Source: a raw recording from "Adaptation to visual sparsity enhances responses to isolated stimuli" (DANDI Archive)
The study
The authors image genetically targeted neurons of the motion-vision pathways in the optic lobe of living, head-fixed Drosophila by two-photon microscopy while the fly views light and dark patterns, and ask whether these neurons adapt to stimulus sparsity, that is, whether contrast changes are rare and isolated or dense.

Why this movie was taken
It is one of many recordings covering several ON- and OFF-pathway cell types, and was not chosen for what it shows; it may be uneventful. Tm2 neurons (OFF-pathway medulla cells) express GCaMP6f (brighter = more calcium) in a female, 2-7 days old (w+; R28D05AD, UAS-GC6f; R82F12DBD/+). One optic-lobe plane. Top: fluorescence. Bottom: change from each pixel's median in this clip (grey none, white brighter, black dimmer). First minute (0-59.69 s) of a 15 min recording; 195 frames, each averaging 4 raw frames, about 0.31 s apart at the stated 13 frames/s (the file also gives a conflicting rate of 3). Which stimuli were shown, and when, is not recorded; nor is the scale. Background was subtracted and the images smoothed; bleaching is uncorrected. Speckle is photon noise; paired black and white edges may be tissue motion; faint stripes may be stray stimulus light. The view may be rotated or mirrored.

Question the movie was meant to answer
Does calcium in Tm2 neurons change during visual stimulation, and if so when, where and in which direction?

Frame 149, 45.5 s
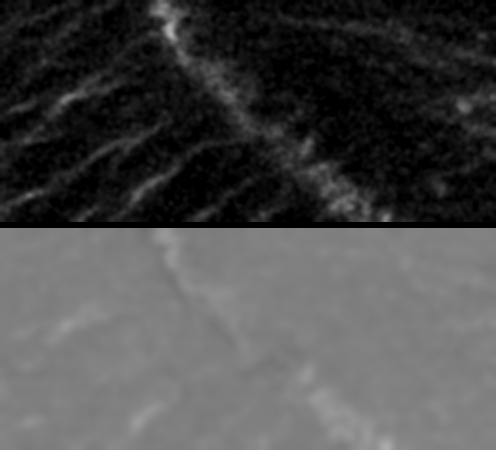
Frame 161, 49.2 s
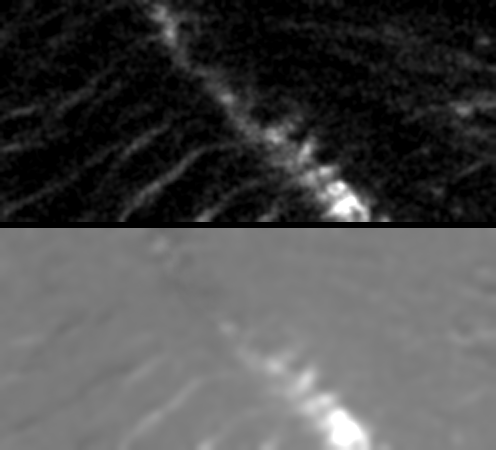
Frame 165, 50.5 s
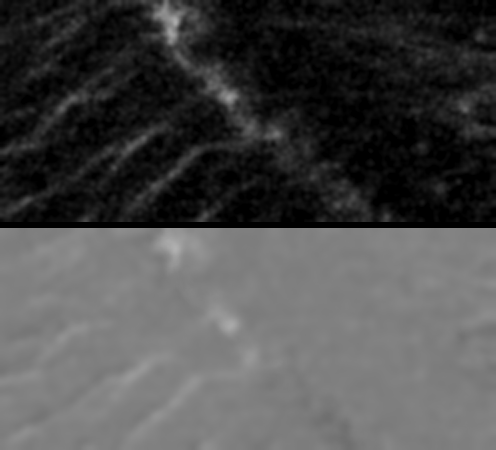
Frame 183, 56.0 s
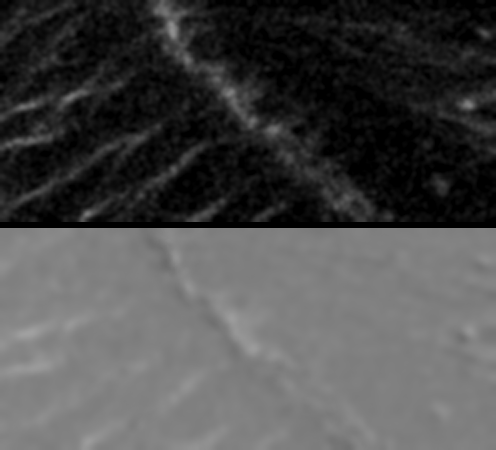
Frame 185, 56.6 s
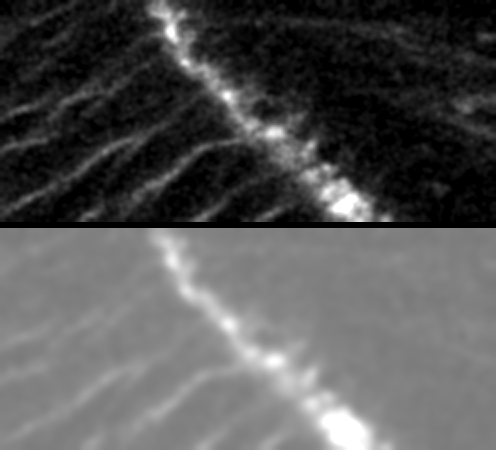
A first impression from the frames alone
A weak second rise follows the eighth sweep, possibly a slow echo in the same forward order. Seen: at 50.5 s the forward-leading arbors are at or slightly below their median. At 51.1 s these arbors and a middle arbor are weakly above it, while the far end has fallen. The notes then record far-end axons and arbors roughly doubling at 51.7-52.3 s. Note 17 called the middle and leading signal a residue, but passive clearance cannot make calcium rise again from baseline. Inference: a weak follow-up wave may run along the band over about 1 s, slower than the main sweep. A faint or slower stimulus feature, delayed surround or network feedback, or spontaneous local activity could drive it. A small focus change between 50.5 and 51.1 s is a serious alternative for the first part.

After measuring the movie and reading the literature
One-off second flicker, not a repeatable echo
After one of four similar bright waves along a row of fly neurons, many of the neurons briefly brightened again in a patchy, roughly ordered way, but this did not happen after the other three waves or after four matching waves in a second fly, so it looks like a one-off event and not a repeatable travelling echo.

Tm2 cells sit in columns along a band, so a visual feature crossing the eye lights the band from end to end. That happens nine times here in alternating directions; four sweeps run in the 'forward' direction. Was the last of these, at frame 161, followed by a slower echo?

First, what counts against an echo. It appears after 1 of 4 forward sweeps in this fly and 0 of 4 in a second Tm2 fly whose sweeps come at nearly the same times. The tests that would decide the cause could not be run: there is no stimulus log, no reference dye and only one minute of the recording.

What is seen is a real second brightening. The leading arbors return to baseline at frames 165-166, then rise 46-75% at 167 (51.1 s). A larger rise follows at 169-171 in some upper-left axons (159%) and an arbor bin (118%). Passive decay cannot do this. Eight of nine bins pass 50% at some point, so it is broader than a single column.

A focus shift is unlikely to be the whole story. The tissue did drift: a reference spot dimmed and image similarity fell. But the reference dims while the neurons brighten, shifts stay at or below one pixel, and other drifting frames show no axon rise. The axon region also covaries with those arbor bins in other quiet frames. Without a reference channel, some contribution remains possible, mostly to the weaker leading part.

The ordering evidence is mixed. In its favour, a diagonal template ranks this event first in the movie (p=0.014), and its bins are ordered better than shuffled bins (p=0.002). Against it, neighbouring bins share signal, which makes both tests liberal: 5 of 16 post-sweep windows pass p<0.03, three of the other four after backward sweeps. Peak time does not track position (rho 0.23, p=0.55), and the bright axon patch was already raised at frame 166, before the leading arbors. At 0.31 s per frame, a traverse of two frames is barely resolved.

The best reading, at about 65%, is a one-off patchy run of local calcium rises. Local rises also occur away from sweeps at frames 73, 113, 117, 154 and 175. Whether they are spontaneous, tied to behaviour or driven by an unlogged stimulus is untested; a stimulus shared by both flies is made less likely by their uncorrelated quiet activity (r=0.06).

The record's abstract mentions no such effect and the paper itself could not be found. The nearest opened paper, PMC8371135, covers Tm2 response polarity; PMC13211874 covers delayed medulla feedback. Neither describes a second wave in the passages read. One unrepeated event is of low interest; averaging forward sweeps over the full 15 minutes would settle it.

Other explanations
1. ORDERED ECHO, DELAYED SURROUND OR NETWORK FEEDBACK, about 10%. For: the order tests above. Against: 0 of 3 other forward sweeps here, 0 of 4 in fly 742; peak-time order not significant; the far axon patch was up first. No perturbation data, so mechanism cannot be tested.
2. WEAK OR SLOW STIMULUS FEATURE, about 13%. For: stimuli are unlogged and a patchy ordered response is what a small moving feature could give. Against: fly 742 is flat then, and quiet-frame cross-fly correlation is 0.06 (shift-null 95% 0.20). Weak test: fields of view and random stimuli may differ between flies.
3. FOCUS SHIFT OR MOTION AS MAIN CAUSE, about 12%. For: similarity of the right reference region falls to 0.81-0.91 in frames 165-175 (median 0.95), its spot dims from a median of 242 to 161-219, and frame 172 jumps 8 px. Against: the reference dims while axon and arbor brighten; shifts at 165-171 are 1 px or less; similarity does not predict the axon signal in quiet frames (r=0.00); 8 other low-similarity frames (33-132) show no axon rise. There is no calcium-insensitive channel, so a shift that brings brighter processes into the plane is not excluded, especially for the small leading part (bin 5 correlates with similarity at 0.35).
4. PASSIVE CLEARANCE. Ruled out for the leading bins, which reached baseline and rose again.

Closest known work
Nearest opened: PMC8371135 (passages). Same: two-photon calcium imaging of OFF-pathway T5 inputs including Tm2. Differs: receptive fields and ON/OFF polarity; the passages read describe no second wave.
PMC13211874 (opened, passages). Same: delayed feedback in the medulla (C2, C3 with fast ON and delayed OFF filter components; silencing C2 delays the Mi1 filter), a mechanism an echo would need. Differs: other cells, no travelling echo in the passages read.
PMC11450186, PMC10213501, PMC3466426: abstracts only. Search for spontaneous activity in the adult optic lobe found nothing comparable.
Left as new: only an unreplicated single event.

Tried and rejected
NEEDED TESTS THAT COULD NOT BE RUN: stimulus log, reference dye, raw 13 Hz frames, the other 14 min.
TESTS RUN: saturation (none at frames 165-171); non-sweep-responsive reference region and spot for focus; diagonal filter over 13 traverse times with 500 shuffles, which also scores near-synchronous events highly (fly 742 frame 111: 3.27); cross-fly correlation (weak, since sweep times differ by up to 3 frames); bin-order permutation and matched windows after 16 sweeps in two flies. First registration run failed on an argument and was rerun.
PROCESSING: averaging 4 raw frames blurs order at 0.31 s, so a 2-frame traverse is barely resolved; it cannot create a rise lasting several frames. Background subtraction acts on the whole frame and cannot make local patches. Alignment jumps affect frame 172, not 165-171. The one-minute excerpt limits the count to 4 forward sweeps.

